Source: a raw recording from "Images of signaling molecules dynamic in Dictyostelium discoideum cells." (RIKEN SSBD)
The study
The authors film starved Dictyostelium amoebae by confocal microscopy to compare where and when two chemotaxis signals, soluble guanylyl cyclase (sGC, which makes cGMP) and the lipid PIP3, localise in the cell. Cells migrate spontaneously or receive the chemoattractant cAMP as a micropipette gradient, a uniform step or brief uncaged pulses.

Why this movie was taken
It is one of several pulse recordings with flashes of different length (others listed: 0.5 and 2 s); this one had 1.5 s. The cells are gc-null (both guanylyl cyclase genes deleted, AX3 background), starved 5-7 h, on glass. Grey is GFP-tagged full-length sGC. They sit in a flow chamber with 4 mM caffeine (blocks their own cAMP production) and 5 nM caged cAMP. One 405 nm flash upstream, logged from 30.0 to 31.5 s (frame 11, counting from 1), releases cAMP that flows past within a few seconds. The cAMP is invisible and the flow direction unknown. Single confocal plane, 31 frames about 3 s apart, 0 to about 90 s; 0.127 µm per pixel (enlarged 2x), no scale bar. Lightly smoothed, fixed contrast, no bleach or drift correction.

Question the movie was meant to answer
Does the distribution of sGC-GFP within the cells change after a brief cAMP pulse, and if so where, when and for how long?

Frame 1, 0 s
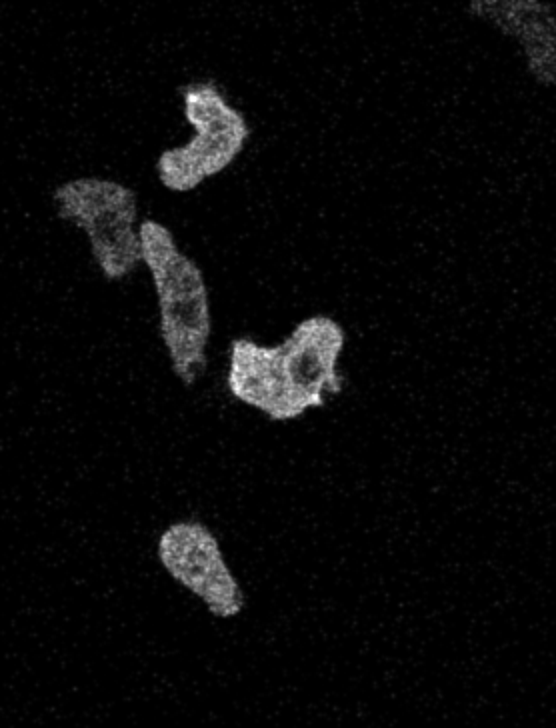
These starved Dictyostelium amoebae are primed to chase cAMP, and at this moment they rest before the flash with most of their guanylyl cyclase in the cytosol. In wild-type cells, cAMP binds surface receptors, mainly cAR1, and G-protein signalling activates sGC within seconds. The resulting cGMP acts through GbpC to promote myosin II filaments at the rear and sides. From other work, sGC protein also binds the actin-rich cortex, especially at the front, so its location may matter apart from its product. Here the tagged enzyme replaces the deleted cyclases, and caffeine silences the cells' own cAMP relay, so the coming pulse should be the main stimulus.

sGC-GFP fills the cytoplasm with a fine grain and is reduced in rounded areas, most clearly in the brightest cell, where the gap is probably the nucleus or a vacuole. That cell also has slightly more sGC along one blunt edge and in a small corner projection, as does one tip of the bent cell. These may be spontaneous cortical patches, though folded or thicker cytoplasm could look similar. The elongated and lobed shapes suggest polarity and protrusion without added cAMP, but one frame cannot show direction. Brightness differences between cells probably reflect unequal expression.

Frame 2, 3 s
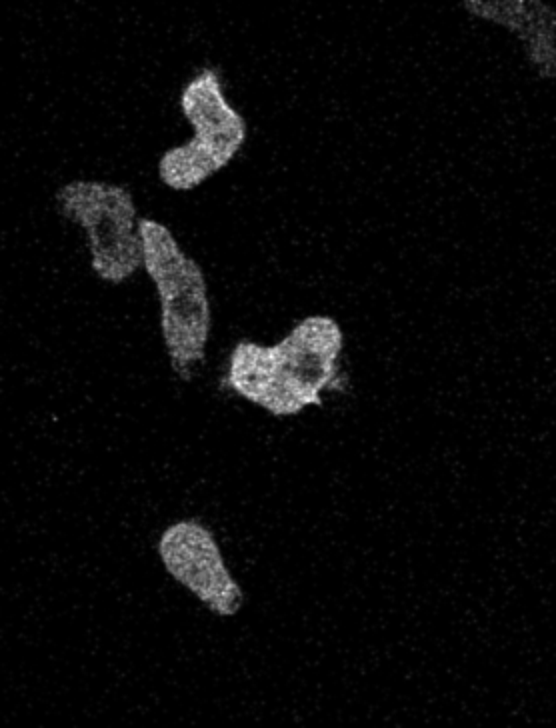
The cells keep remodelling their edges without added cAMP, and in the bent cell the sGC rearranges along with the edge. Its upper end pushes out from a broad, fuzzy margin into a narrow tip within 3 s. The bright spot at that end's corner fades, while a thin rim of sGC now lines the tip and the adjoining outer side. This favours a short-lived cortical patch over a fixed clump, probably cytosolic sGC binding and leaving new actin-rich cortex, although movement of the edge through the confocal plane could contribute.

The brightest cell puts out faint, thin extensions from its blunt edge and keeps its sGC-rich corner. The dimmest of the central cells rounds out its lower end slightly, with no clear rim. The slender cell and the lowest cell barely change, and their sGC stays mostly cytosolic. The baseline before the flash therefore includes local, spontaneous enrichment, so a cAMP response must stand out by spreading along edges that are normally bare, in several cells at once.

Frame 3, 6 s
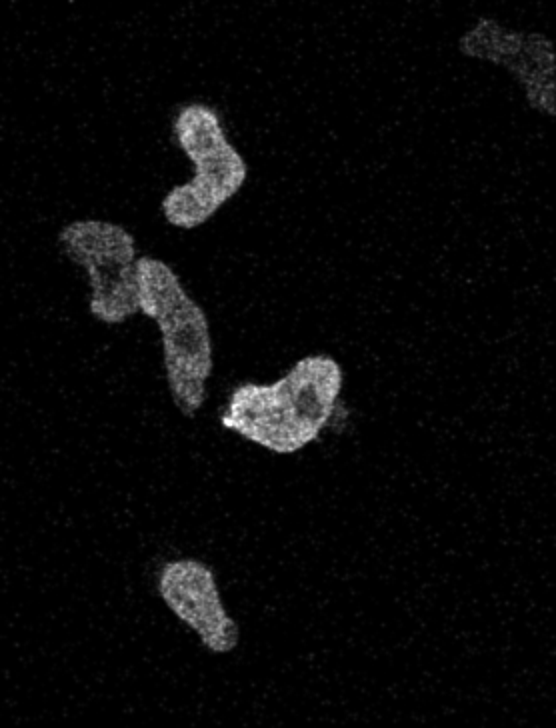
SGC keeps gathering at small, separate sites along the cell edge, each cell on its own schedule, as expected for spontaneous cortical activity before the flash. The brightest cell loses the sGC-rich corner it had kept until now and shows a compact, much brighter spot at the opposite end, where faint extensions showed at 3 s. New actin-rich cortex there probably binds cytosolic sGC, though a small fold or retracting projection packed with cytoplasm could look the same.

The slender cell bulges sideways against its dim neighbour and gains a modest sGC patch on that bulge, perhaps a small protrusion made at the contact. The bent cell's narrow tip rounds up and its thin rim of sGC fades, so that enrichment lasted only about one frame. The lowest cell has a small, dim, rounded lobe at its narrow end, possibly a bleb or a vacuole. All cells shift together by the same amount, which is stage movement, not migration.

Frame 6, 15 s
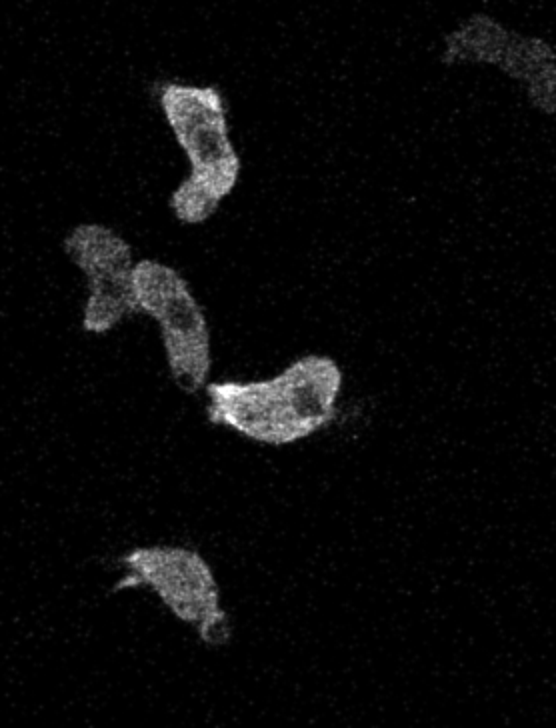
Before any cAMP arrives, several cells have fronts that sGC follows. In the brightest cell, the compact spot fades by 12 s as the neighbouring corner of the same end brightens, and by 15 s a ragged, sGC-rich edge advances there toward the slender cell. This supports an active protrusion at that end over a retracting one. The lowest cell sends out a dim, fuzzy extension from its broad end by 9 s, and by 15 s it has sGC-rich spikes. The bent cell's upper end advances and broadens while its sGC moves from one side at 9 s, along the rim at 12 s, to the opposite corner by 15 s. That turnover fits cytosolic sGC repeatedly binding newly built actin cortex, though actin is not labelled and ruffles or folds may add signal.

The slender cell loses its contact patch by 9 s and draws in its opposite end by nearly 3 µm, probably its rear. The lowest cell's rounded lobe now shows a dim centre inside a rim, which favours a vacuole, perhaps contractile, over a bleb filled with cytosol.

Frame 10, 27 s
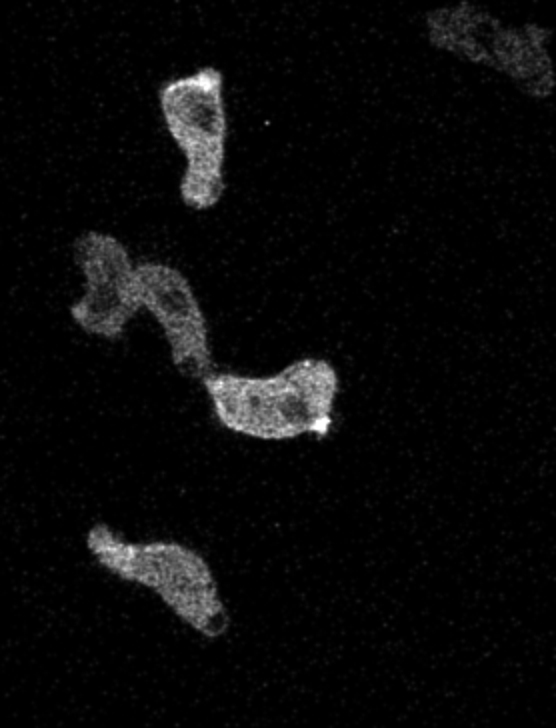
The cells keep building and dropping sGC-rich fronts without cAMP, and the brightest cell switches ends. Its ragged edge beside the slender cell concentrates sGC into two corner patches at 18 s, fades through 21 s and is almost uniformly cytosolic by 24 s. At 27 s a compact, intense spot appears at the opposite end, next to where faint material lay outside the cell at 15-21 s. This is probably a new or returning protrusion binding sGC, though a fold could add signal.

The bent cell straightens and advances. Its sGC-rich corner spike fades by 24 s, then a bright bulge forms at the same corner. The lowest cell replaces its spikes with one tapering extension that becomes a blunt pseudopod by 27 s, with sGC strongest near its base rather than its tip. Its vacuole persists.

The dim cell also gains a small bright tip at 27 s. These near-simultaneous patches precede the flash, so they cannot be counted as a response, and synchrony across a few cells is weak evidence by itself.

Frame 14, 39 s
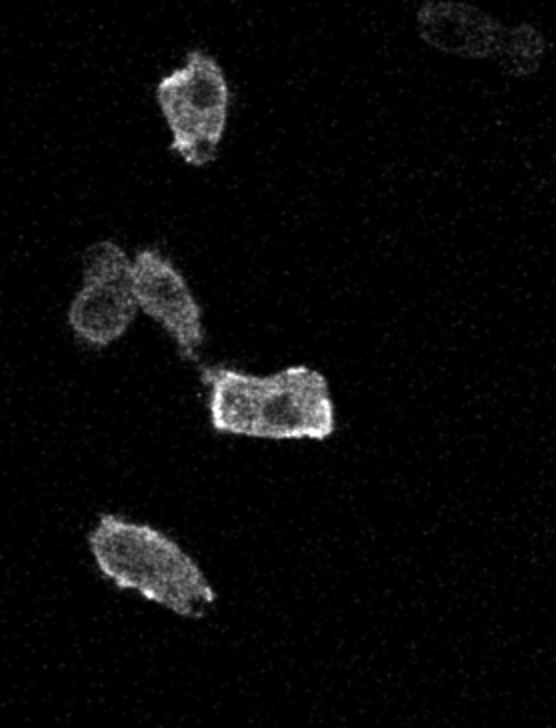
The cells now recruit sGC from the cytosol to the cortex almost together, the expected response to cAMP spreading over their surfaces. At 33 s, just after the flash, sGC is still mostly cytosolic with some old local patches; the bent cell pushes a smooth, sGC-poor cap beyond its former bright front, perhaps a bleb. By 36 s, sGC lines most of the perimeter in the brightest and lowest cells. Their interiors dim by about 15-20% while their total signal holds steady, so it is probably moving from the cytosol. The bent cell gains a thinner rim that is strongest at 39 s. The slender and dim cells show little above their usual edge signal, and the most distant cell is too faint to judge. Unlike the earlier patches, sGC now also lines edges that were bare, including the brightest cell's side facing the slender cell, which focus drift alone would not explain.

From other work, cAMP triggers a burst of cortical actin assembly within seconds (PMC3795335), which probably supplies the binding sites. At 39 s the rims persist, but sGC is becoming patchy in the lowest cell. The bent cell shortens from about 19 to 14 µm, perhaps a "cringe", though it was already drawing in its rear by 33 s; the lowest cell shortens only slightly. The slender cell pulls its thin tip away from the brightest cell by 39 s. cGMP production itself is not visible.

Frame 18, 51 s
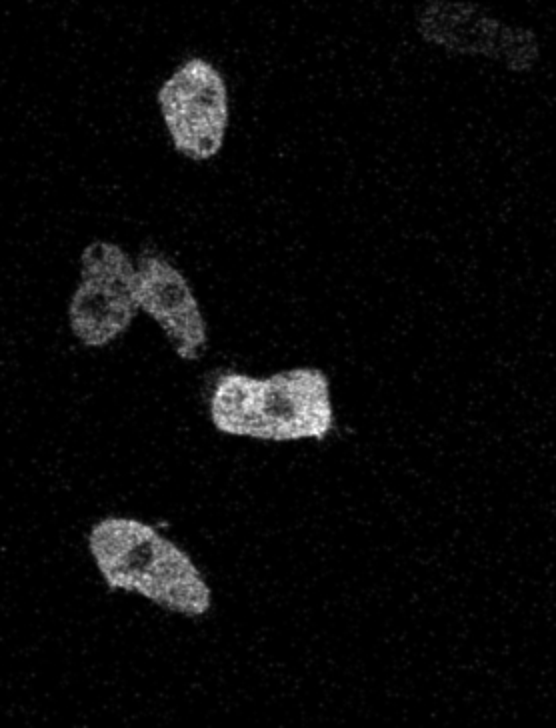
The cells release sGC from the cortex back into the cytosol, ending the pulse response quickly. In the brightest cell the rim is broken and weaker by 42 s, lasting longest at its two ends, and is largely gone by 45-48 s. The lowest cell follows a similar course. Interiors brighten as rims fade, which supports return to the cytosol over bleaching or degradation. The brightest cell's interior ends about 25% above its level just before the flash, so a change in thickness or focus probably adds to this. The clear perimeter phase thus lasted only about 6-9 s.

The binding sites probably vanish as the cAMP-triggered actin burst disassembles, through adaptation, loss of cAMP as it flows past, or both; one brief pulse cannot separate these.

By 51 s, sGC is more evenly cytosolic than before the flash, and the old front patches are mostly missing. The bent cell has rounded to about 13 µm long and the lowest cell has a smoother outline, suggesting a pause in protrusion, perhaps with myosin-driven cortical tension. The lowest cell's vacuole disappears between 42 and 45 s, consistent with contractile vacuole discharge, while a rounded vacuole stays visible at the bent cell's rear.

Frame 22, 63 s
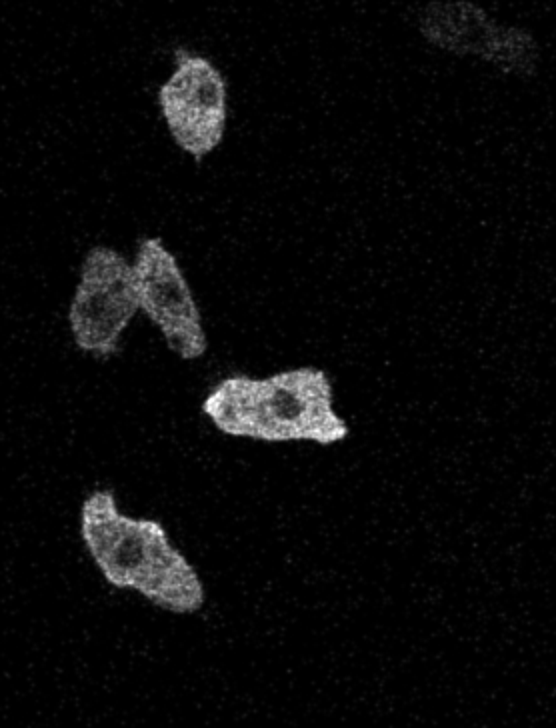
The cells restart protrusion about 25-30 s after the flash, and sGC returns to local patches instead of a second whole-perimeter rim. The brightest cell stays mostly cytosolic at 54 s, then by 57 s gains an sGC-rich spot at the corner away from the slender cell, the end that was bright at 27 s. That corner grows into a blunt projection by 63 s, while the opposite end sharpens into another sGC-rich tip, so two fronts may be competing.

The lowest cell pushes out a pseudopod from its broad end between 57 and 63 s, with sGC along its outer side and on a separate shoulder. The slender cell's upper end advances mainly between 57 and 60 s, and the bent cell gains small projections by 63 s.

In other work, a slower second phase of actin assembly and pseudopod extension follows the first cAMP burst. This could be that phase or simply resumed spontaneous activity; the similar pre-flash patches prevent a firm choice.

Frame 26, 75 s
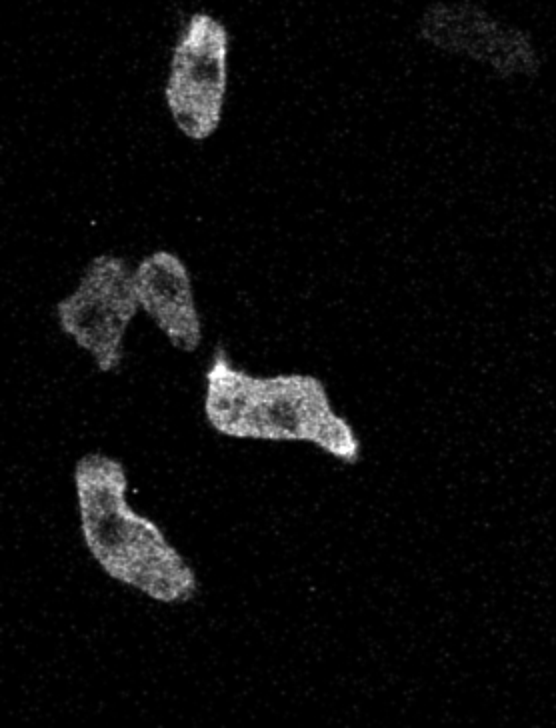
The cells move from restarting protrusion to sustained, separate fronts, with the strongest sGC held locally. The brightest cell keeps both ends active. At its end nearer the slender cell, the sGC-rich tip of 66 s spreads along the edge by 69 s, gathers at the neighbouring corner by 72 s and sprouts a thin spike at 75 s. Around 69 s a fainter line of sGC also covers more than half of its edge, more than before the flash but weaker than at 36 s, and it fades by 75 s. Its opposite projection lengthens and stays sGC-rich, so neither front has won. This turnover again fits cytosolic sGC binding new actin cortex, though thin folds may add signal.

The bent cell elongates, its sGC-rich upper end advancing nearly 4 µm while the rear follows by about 2 µm. The lowest cell's pseudopod also extends and broadens. Its tip stays dim, but sGC is enriched just behind it, as if binding lags the advancing edge there. The dim cell gains two weakly marked projections, while the slender cell's upper end withdraws and rounds off, making its earlier advance short-lived. These independent behaviours resemble the pre-flash state, but the brightest cell's broader edge line keeps a late response to the pulse possible.

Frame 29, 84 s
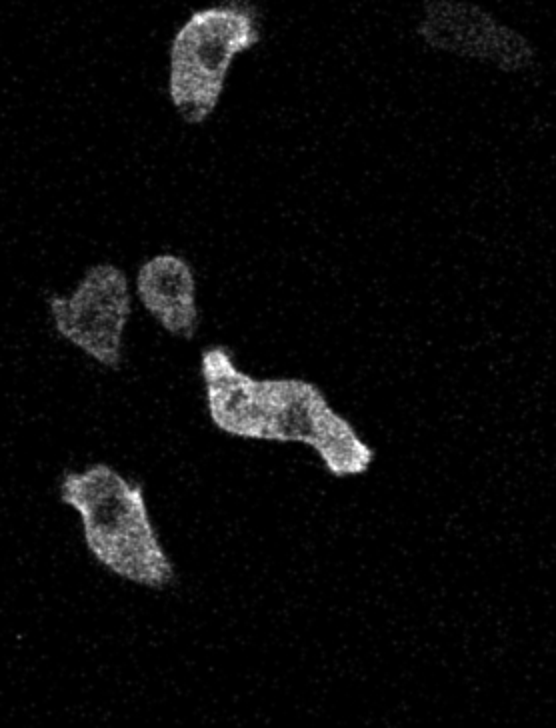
The cells now steer with their local fronts, and sGC follows each one. The bent cell turns: sGC at its upper end splits between two corners by 78 s, a pseudopod grows sideways from one of them by 81 s, and by 84 s the cell is hooked, its rear drawing in behind. The other corner keeps an sGC-rich edge but does not extend sideways. Enrichment along the new front again fits cytosolic sGC binding fresh actin cortex.

The brightest cell still has two fronts and stretches between them. Its thin spike thickens into a blunt, sGC-filled projection by 84 s, so it was a protrusion in the making rather than only a fold. The opposite end advances and widens, with sGC along its edge.

The lowest cell fills its concave side by 78 s with an sGC patch there, which sharpens into a small point while a second projection forms at its upper end and its rear withdraws. The dim cell gathers sGC at one projecting corner at 78-81 s. The slender cell shortens and separates from the dim cell by 81 s. About 50 s after the flash, no synchronous second rim has appeared.

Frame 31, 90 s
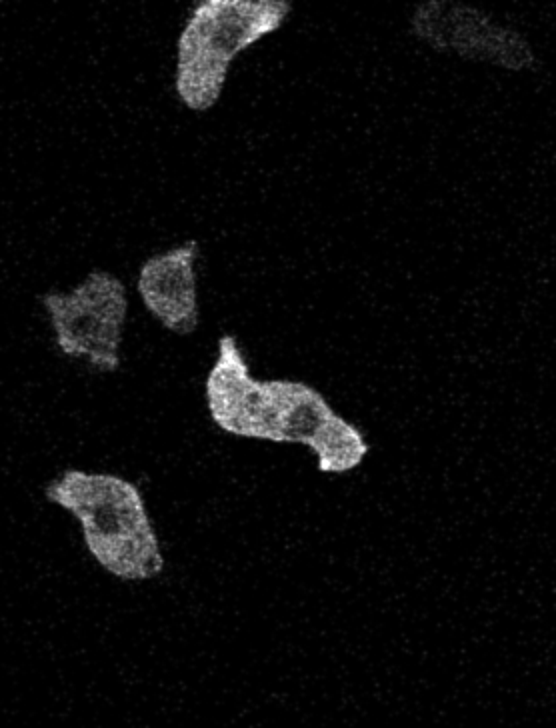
The cells end the movie with independent fronts that keep winning or losing. The bent cell commits to its turn: its sideways pseudopod advances about 4 µm with sGC strong along its inner side, and its rear follows. Part of this front leaves the field at 87-90 s, so sGC along its outer edge cannot be fully judged. A small vacuole at that rear is sharp at 87 s and gone by 90 s, probably a contractile vacuole discharging.

The brightest cell narrows the projection nearer the slender cell into a tapered, sGC-filled one. Its opposite end stops advancing and rounds up, as its sGC-rich edge breaks into two corner spots, the inner one intense. The lowest cell absorbs its small side point and most of the sGC there while extending its upper projection. The slender and dim cells gain modest sGC at new corners.

Overall, sGC lined much of the perimeter, most clearly in the brightest and lowest cells, within about 5 s of the flash and for roughly 6-9 s, before local patches returned. Without a control for light alone in this movie, attributing that to cAMP rests on other work.

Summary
Starved Dictyostelium cells hold most sGC in the cytosol, where it can exchange with binding sites at the cortex. From other work, those sites depend largely on actin (PMC11988041), and cAMP receptors drive both actin assembly and cGMP synthesis; neither is visible here. From 0 to 30 s, without added cAMP, the cells extend and abandon protrusions while sGC forms short-lived patches, often at advancing edges. At 33 s, just after the flash, sGC is still mostly cytosolic with local patches. By 36 s it lines much of the perimeter in the brightest and lowest cells while their interiors dim and their total signal holds, which supports recruitment from the cytosol. The rims persist at 39 s, break up from 42 s and are largely gone by 45-48 s. At 51 s sGC is more even than before the flash, and the bent cell has rounded up. From about 57 s local sGC-rich fronts return, and by 90 s the bent cell has turned while the brightest cell still stretches between two ends.

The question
Partly, with clear timing. sGC-GFP moves from the cytosol to much of the cell edge within about 5 s of the flash's end (36 and 39 s), against a mostly cytosolic state at 33 s. The rims weaken at 42 s and are largely gone by 45-48 s, lasting about 6-9 s. The brightest and lowest cells show this best and the bent cell has a thinner rim; the slender and dim cells show little, and the most distant cell is too faint to judge. Later enrichment (57-90 s) is mostly local and staggered between cells. At about 69 s it covers more of the brightest cell's edge than before the flash, so a weaker second phase is possible but not shown. In companion recordings, a 2 s flash gave a clear rim at the same 36-39 s in its one cell, another 1.5 s flash gave a weaker one, clearest in one cell, and a 0.5 s flash gave no clear shared rim. This fits a response that grows with the dose released, but with few cells, 3 s sampling and no light-only control, it does not prove that cAMP was the cause.

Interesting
1. The cells lose most old sGC patches and smooth their outlines around 51 s, before new fronts form. A brief pulse may reset the front machinery, perhaps through a refractory period. Moderate confidence in the pause, low in the cause. Test with many cells, light-only controls and paired pulses at varied intervals, imaging an actin reporter alongside sGC.

2. The lowest cell's pseudopod carries sGC just behind a dim tip, both at 27 s and at 63-75 s, and the bent cell's cap at 33 s is sGC-poor. The bent cell's new front at 84-90 s is rich in sGC instead. sGC may mark a particular, perhaps older, cortical state rather than every advancing edge. Moderate confidence, since one plane can miss cortex and thin tips look dim. Test with volume imaging of sGC, actin and a volume marker.

3. The slender and dim cells respond weakly beside stronger responders. Their low signal, refractoriness or contact with each other could explain this, and low signal alone could hide a thin rim. Low confidence from two touching cells. Test by comparing isolated and touching cells matched for expression.

